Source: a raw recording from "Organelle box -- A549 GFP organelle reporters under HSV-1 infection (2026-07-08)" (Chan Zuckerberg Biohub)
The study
Live A549 human lung adenocarcinoma cells, each well carrying one GFP-tagged organelle marker, are filmed uninfected or with mCherry-tagged herpes simplex virus 1 (HSV-1) at MOI 3, on a spinning-disk confocal.

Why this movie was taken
It is one field of a collection made to record organelles and cell state with and without infection; nobody chose it for what it shows. This is an infected well (B1). Other movies with this marker come from infected wells B1 and C1 and uninfected wells A1 and D1. Four panels of one field: top left, GFP-SEC61B (endoplasmic reticulum marker), a maximum projection that may not span the cells' whole depth; top right, label-free phase, one plane; bottom left, the virus's mCherry, which fills infected cells, one plane; bottom right, Hoechst (DNA), one plane. Seven frames, at 0, 3, 6, 9, 12, 15 and 18 h after virus was added; 0.351 µm per pixel. Cells can move, divide or detach unseen between frames. Contrast is fixed, gamma 0.7; the brightest parts can saturate. Fluorescence is reduced in size. Bleaching, drift and focus are uncorrected.

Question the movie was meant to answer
Do the ER marker, cell shape, DNA stain and viral mCherry signal change over 18 h after virus is added, and if so, when and in which cells?

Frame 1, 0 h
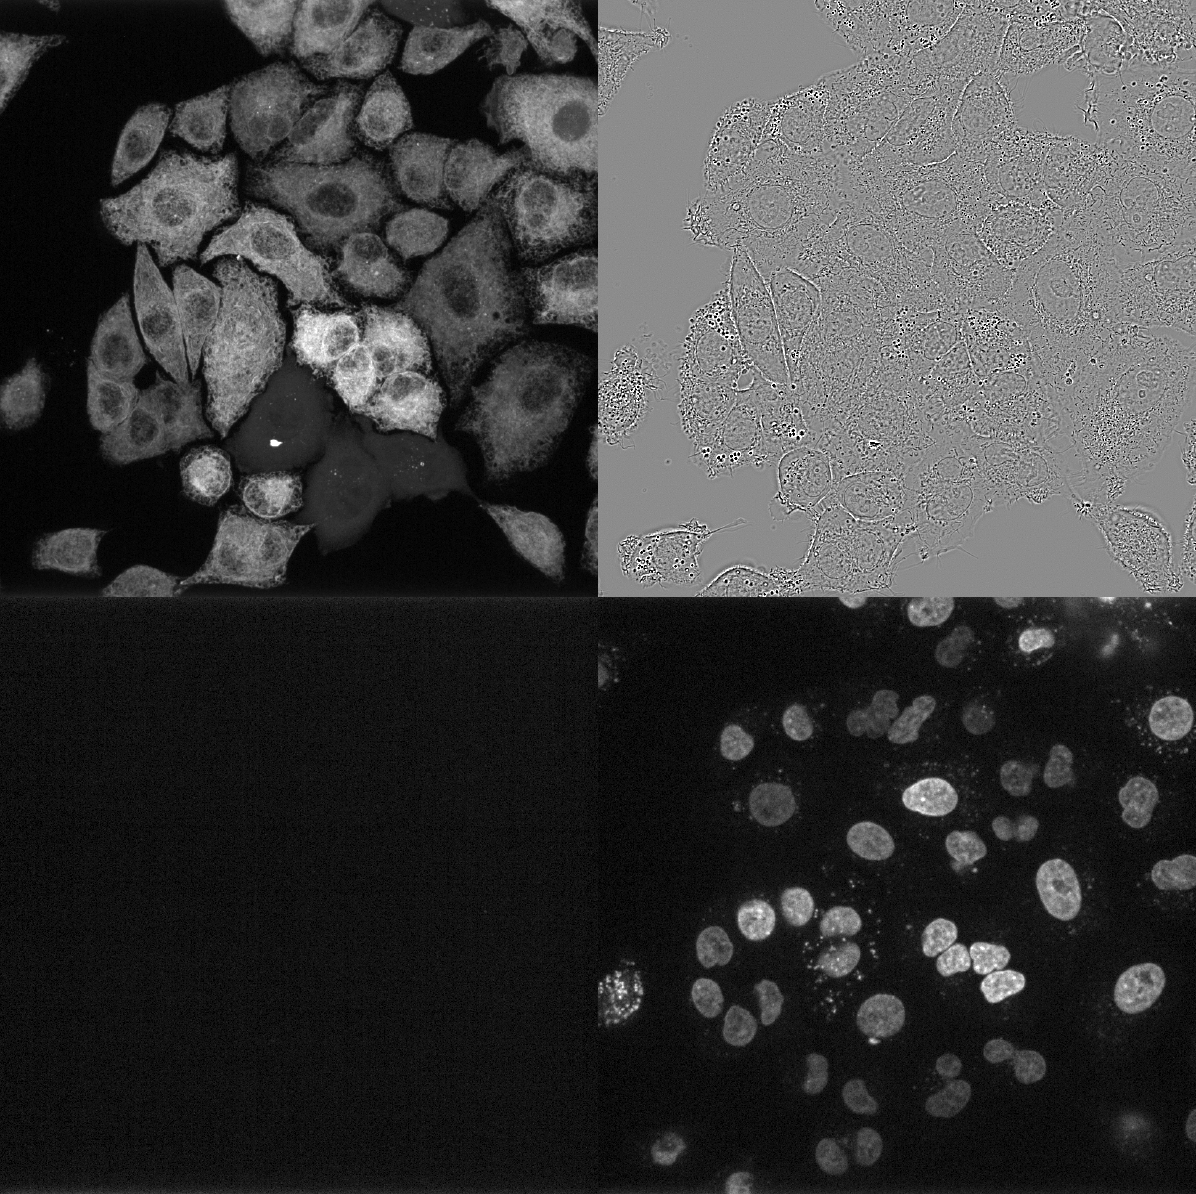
These A549 cells, lung epithelial tumour cells, carry GFP-SEC61B, a tagged subunit of the translocon through which ribosomes thread new secretory and membrane proteins into the ER. The ER is continuous with the nuclear envelope, so the marker outlines the nucleus and fills the cytoplasm. HSV-1 depends on both: in other work its DNA enters through nuclear pores and replicates in the nucleus, its capsids leave by budding through the nuclear envelope, and its glycoproteins are made at the ER. At MOI 3, random delivery would give about 95% of cells at least one infectious particle, though timing should vary.

At 0 h the cells look uninfected. None shows mCherry above background, as expected before viral genes are expressed. Most are spread and adherent in a cohesive island, with a reticular ER dense around the nucleus and thinner toward the edges. Hoechst shows smooth oval or lobed nuclei, many with dark nucleolar gaps.

The population is already uneven. Four tightly packed cells, perhaps sisters, carry much more GFP-SEC61B, while a few neighbours have only faint, diffuse signal and have probably lost or silenced the reporter. Two small, rounded cells and Hoechst-positive specks outside some nuclei also predate any viral effect, so each cell must serve as its own baseline.

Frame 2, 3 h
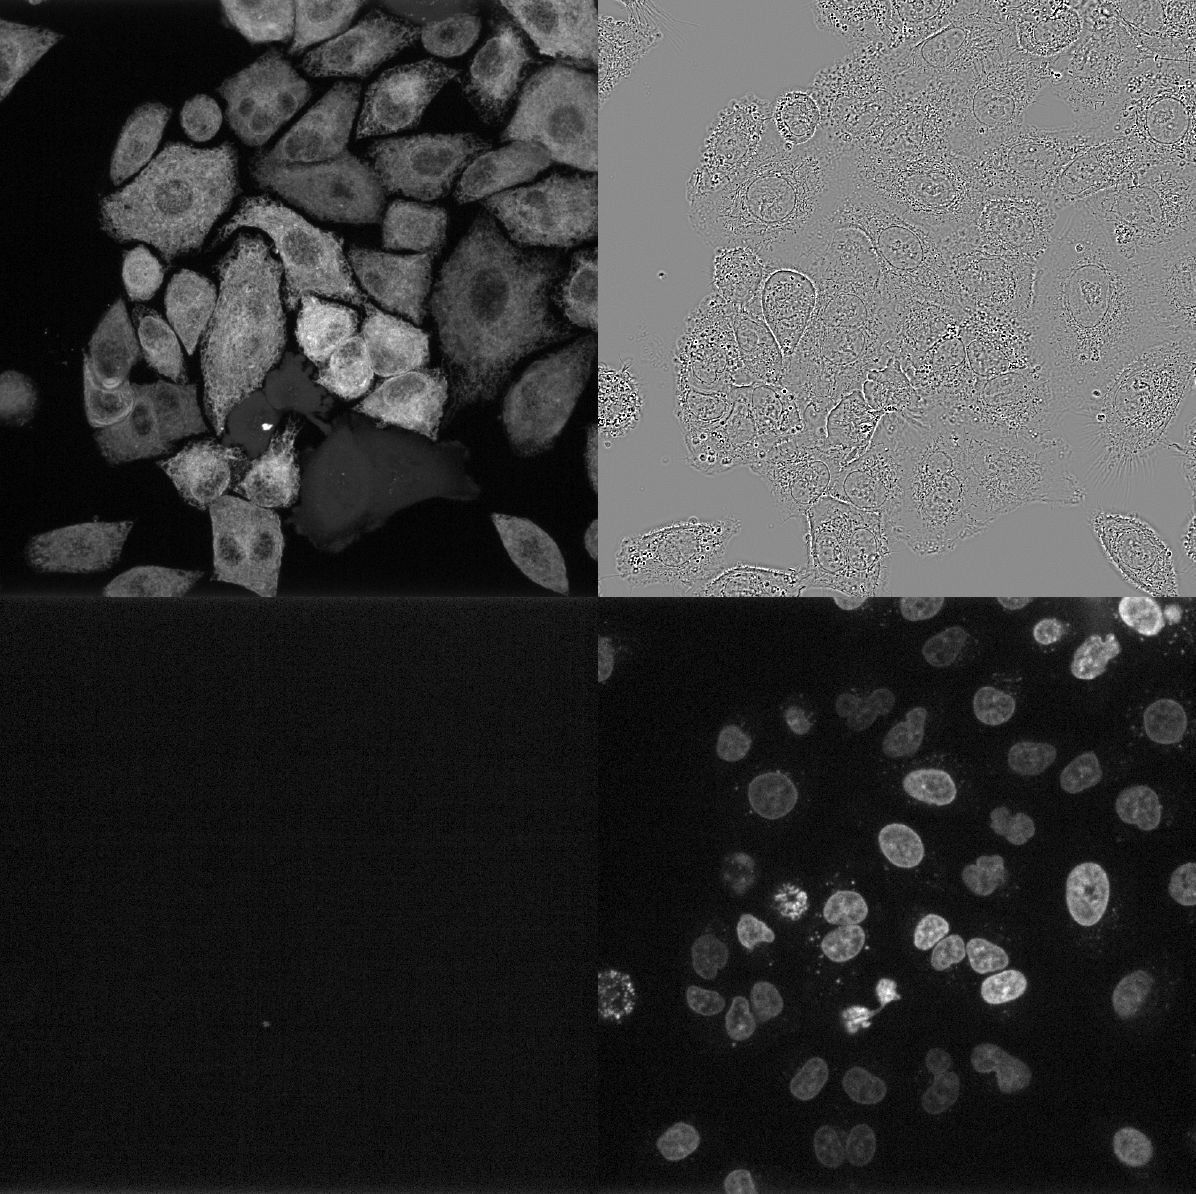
At 3 h the cells still behave mainly as a growing, motile population. One cell with very faint SEC61B is finishing division: its chromosomes form two compact masses still joined by a thin DNA thread, probably lagging or unresolved chromatin. A narrow neighbour has probably entered prometaphase, with condensed chromosomes in a ring, although its body is still teardrop-shaped and not yet round. HSV-1 can block the cell cycle in other work, so these cells either committed before any block or are not yet affected.

The two rounded cells noted at 0 h have spread, so they were not dying, and may have just divided. Two other small cells are now rounded without condensed chromosomes.

No cell has filled with mCherry. The one faint speck coincides with the very bright GFP aggregate, so bleed-through or autofluorescence is likelier than infection. Virus may be entering or expressing early genes undetected. Several nuclei show a crisper Hoechst rim, perhaps early chromatin change, but focus could explain it. The ER shows no consistent change.

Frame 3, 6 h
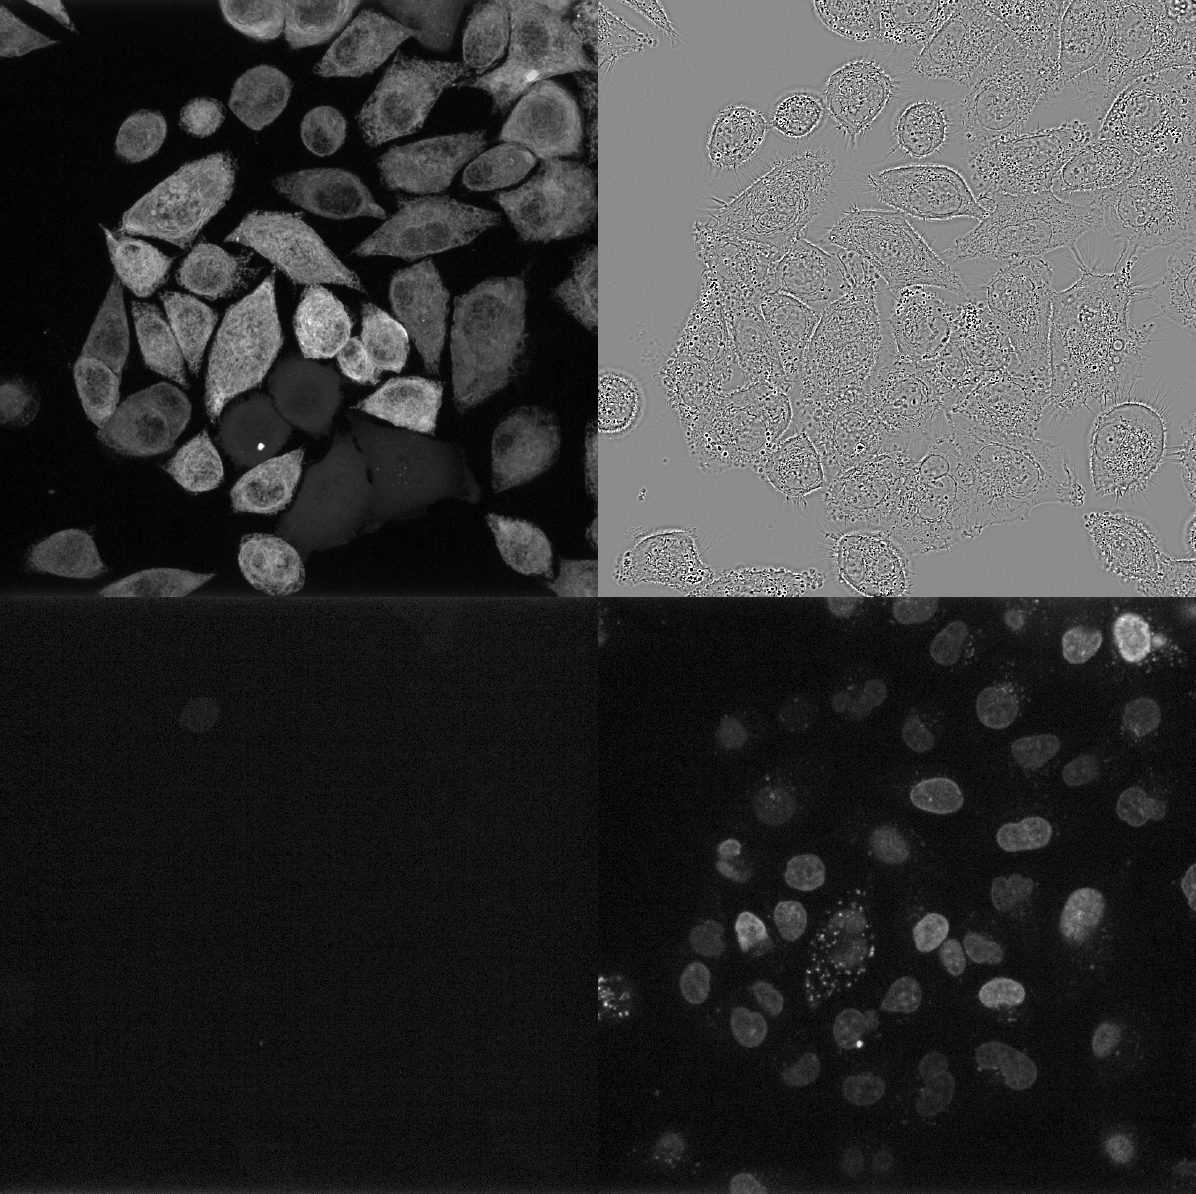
Infection is now becoming detectable in two cells with different shapes. A small cell at the island's edge has faint mCherry throughout its body and was already rounded at 3 h, so rounding preceded detectable mCherry there. A large faint-SEC61B cell at the field's margin is fainter still but just above its surroundings, and it remains spread.

Many mCherry-negative cells have also shortened or rounded, opening gaps and leaving fine retraction fibres, while their SEC61B-labelled ER has drawn in with them. The area covered by SEC61B-bearing cells has fallen from about 59% at 0 h to 50%. Uninfected fields filmed alongside spread over the same period, so retraction is probably an early response to virus or inoculum, in cells still below mCherry detection, and not ordinary culture behaviour. A few retracted cells already carry bright SEC61B caps or patches at their edges, perhaps compacted ER.

One retracting cell's ER now surrounds small round voids, perhaps vacuoles. Many nuclei look dimmer and smoother, perhaps from chromatin change, though focus or bleaching could contribute. A binucleate cell still carries the extranuclear Hoechst specks it had at 0 h, possibly dye in lysosomes.

The dividing faint-SEC61B cell has produced two daughters, and the prometaphase neighbour has probably divided too, so both mitoses apparently finished despite virus exposure.

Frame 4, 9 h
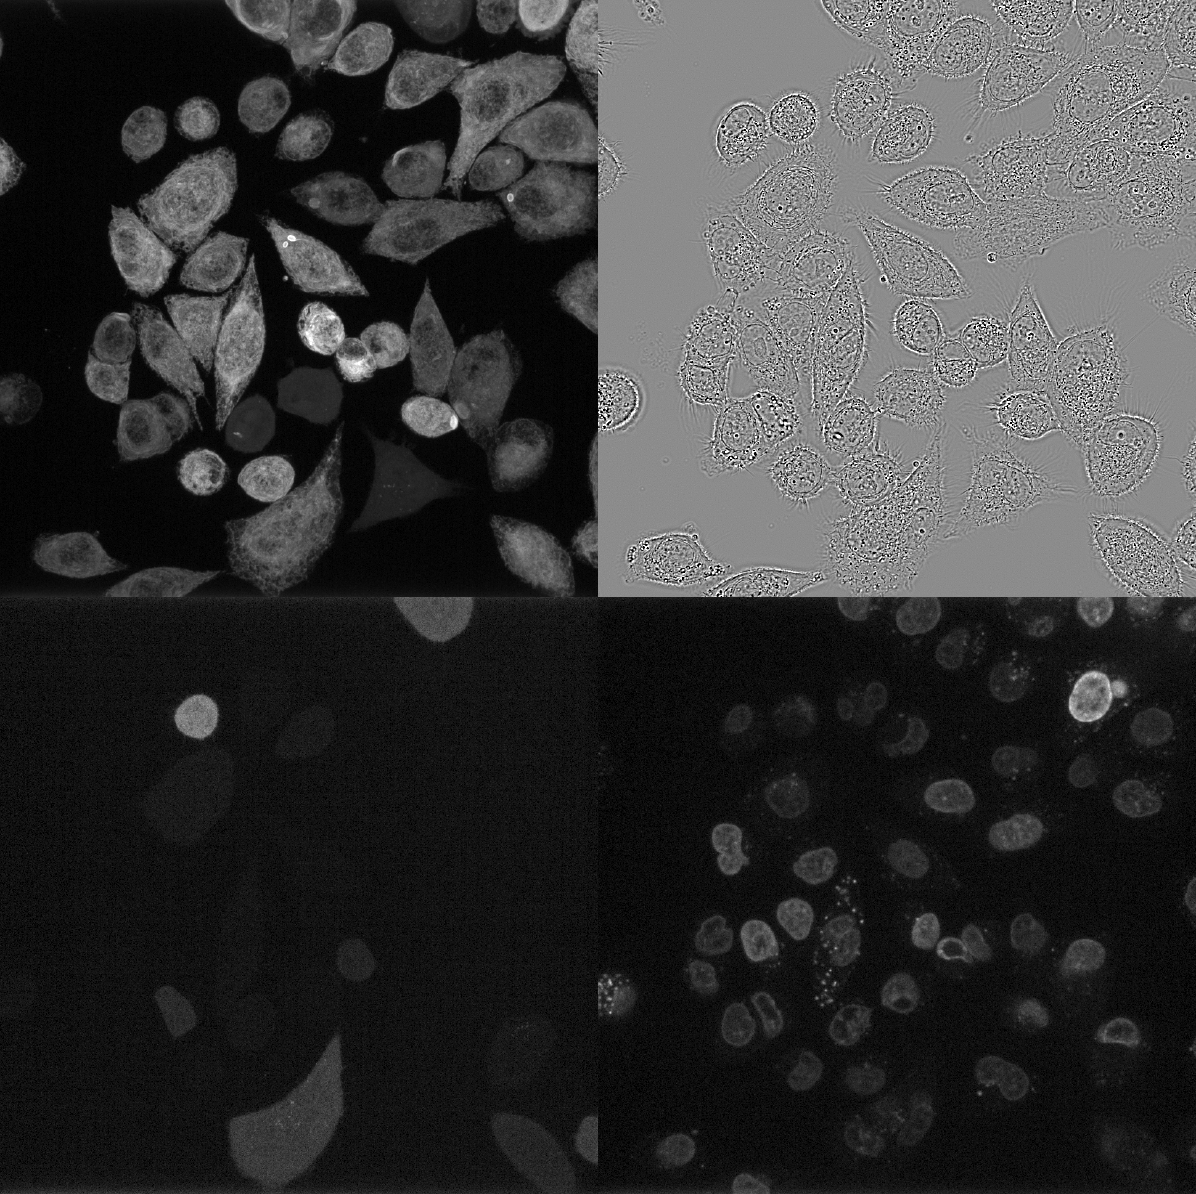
Viral gene expression is spreading through the population, but unevenly. The edge cell first seen at 6 h is now strongly mCherry-positive, the spread faint-SEC61B cell at the field's margin nearly as much, and at least ten others have become weakly to moderately positive. Roundness does not predict mCherry level, since two of the more strongly positive cells are broadly spread.

One spread positive cell occupies the sites of both a rounded SEC61B-bright cell and a faint neighbour, each binucleate at 6 h, and has several nuclei, diluted ER signal and mCherry throughout. The two have probably fused, as HSV-1 glycoproteins can cause; one spreading over the other remains possible.

In several mCherry-positive cells DNA now lies in rims or crescents around dark interiors, best explained by growing viral replication compartments pushing host chromatin outward, as described in other infected cells (PMC6832731). Uninfected nuclei filmed alongside stay filled, which strengthens the case for infection over defocus.

The bright SEC61B rings, caps or crescents begun in a few cells at 6 h are now more distinct, many in cells without clear mCherry. These are probably stacked or whorled ER. Overexpression alone is an unlikely cause, because strongly labelled uninfected cells keep a reticular ER; early infection or stress fits better. Retraction continues, now including some faint-SEC61B cells.

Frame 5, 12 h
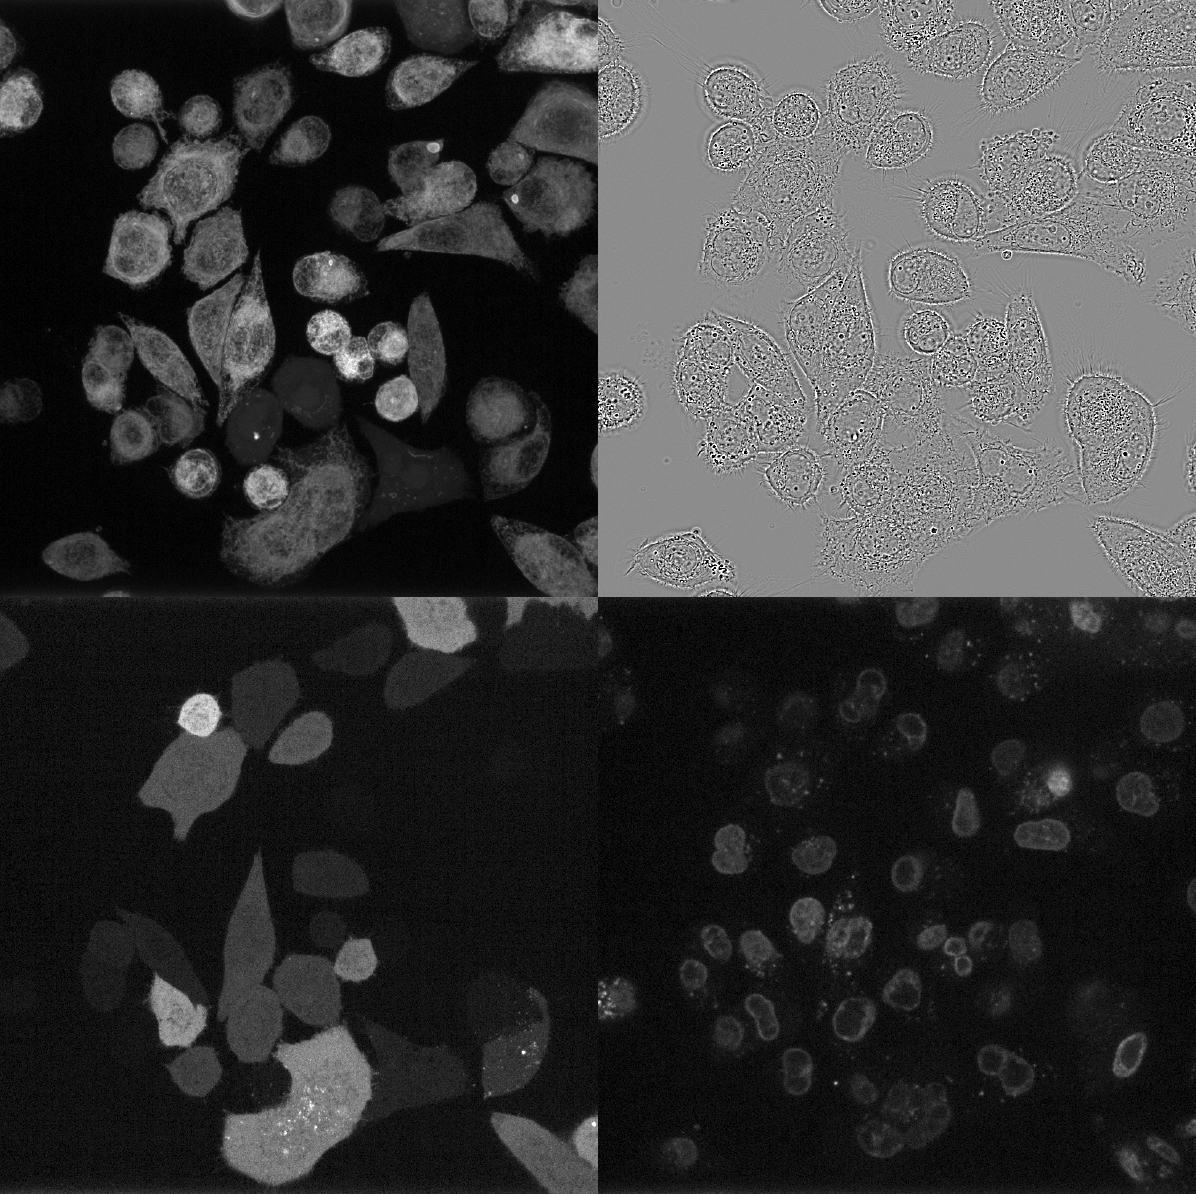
Viral expression is now climbing steeply: every cell clearly mCherry-positive at 9 h and still in view has brightened, and roughly ten more have crossed detection. Newcomers remain dimmer, which fits staggered first-round infection, though spread from early producers could contribute. The upper-right group remains mostly mCherry-negative, yet some of its cells have retracted or rounded, so shape still does not track the reporter.

The broad multinucleate cell now has strong mCherry throughout one shared outline and several clustered nuclei, strengthening the case for a syncytium. A rounded SEC61B-bright neighbour indents it but stays almost dark in mCherry, so contact has not led to fusion there. The syncytium's bright puncta may be aggregated reporter or reporter in lysosomes; plain autofluorescence is unlikely, because uninfected cells show no such puncta.

More nuclei show thin or lobed Hoechst rims around dim interiors, consistent with expanding replication compartments. Bleaching or focus could add to the overall dimming, but uninfected nuclei also dim without hollowing out. Patchy, void-containing ER persists in rounded cells with and without mCherry, so it cannot yet be attributed to late infection.

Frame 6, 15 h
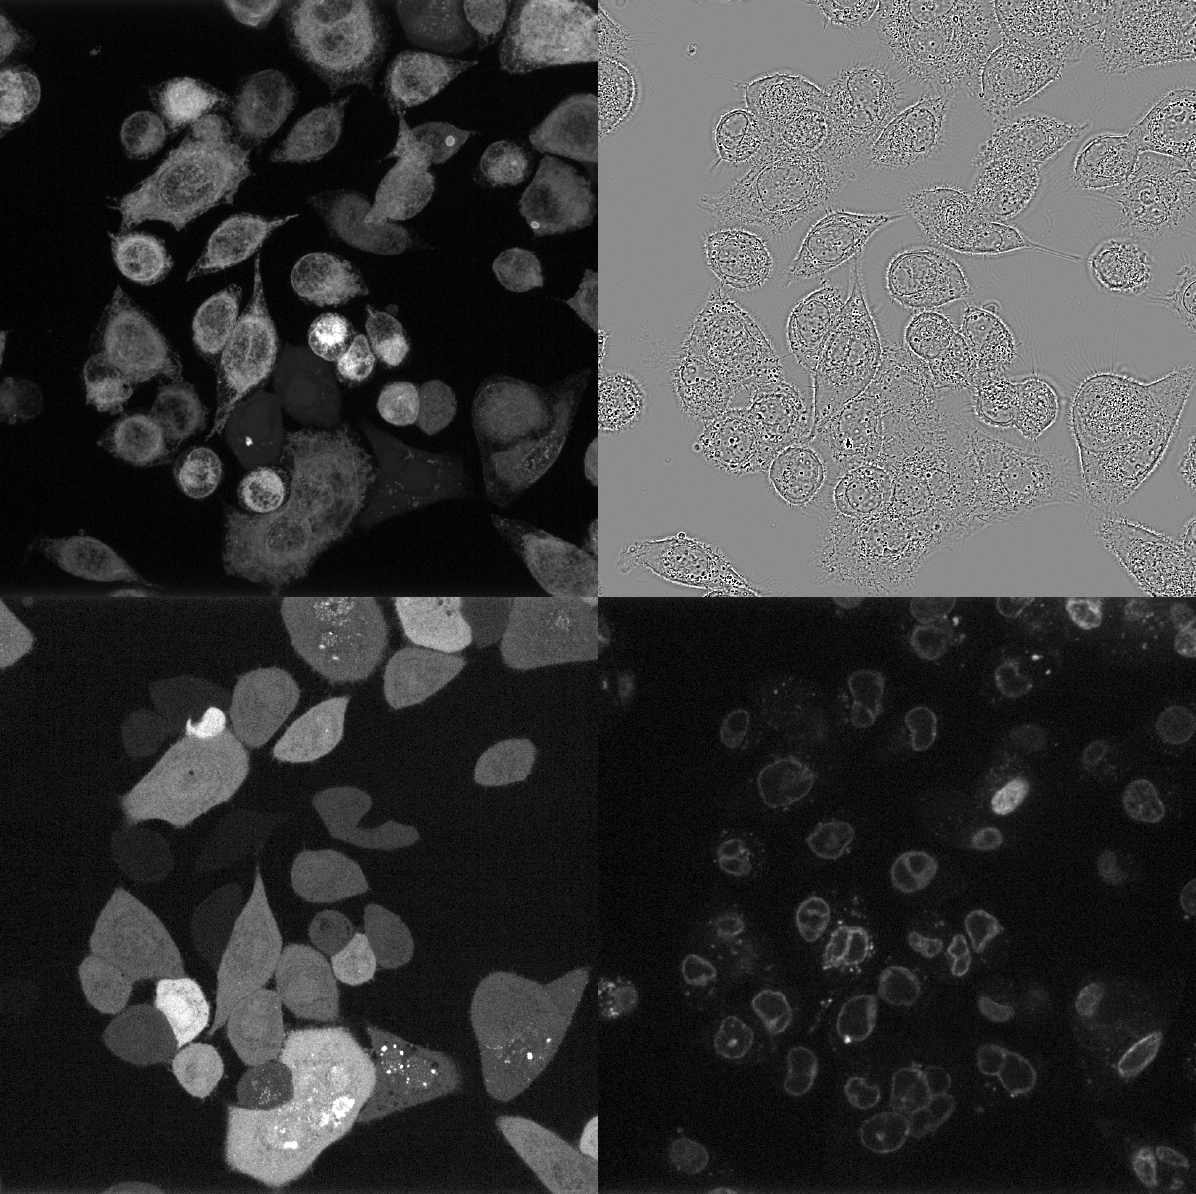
Viral expression now reaches most cells in the main island. Earlier positives have generally brightened, and several cells dark at 12 h are now moderately positive, including one in the upper-right group. Late first-round infection or spread from early producers could both explain these. The edge cell that expressed first is an exception in extent: a rounded SEC61B-bright neighbour has moved against or over it, leaving only a very bright mCherry crescent in the imaged plane.

The paired cells beside the island now have nearly equal mCherry because the dimmer one has caught up. SEC61B still marks two cell bodies separated by a dark seam, so this looks like parallel expression and not fusion. The SEC61B-bright cell indenting the syncytium has become positive yet keeps a sharp, dimmer border, so it too probably expresses its own mCherry. Puncta have grown in several positive cells, probably reporter in lysosomes or aggregates.

Hoechst is now mostly thin rims, some crossed by strands, around dark interiors, as expected if replication compartments fill nuclei. SEC61B is also changing there: coarse puncta lie over the nucleus of one of the paired cells, and fine lines or contours over a few other positive nuclei. One mCherry-dark cell instead has a bright, compact nucleus, perhaps stressed.

Some rounded cells have re-spread, with SEC61B following them, so retraction is partly reversible and not a reliable sign of late infection.

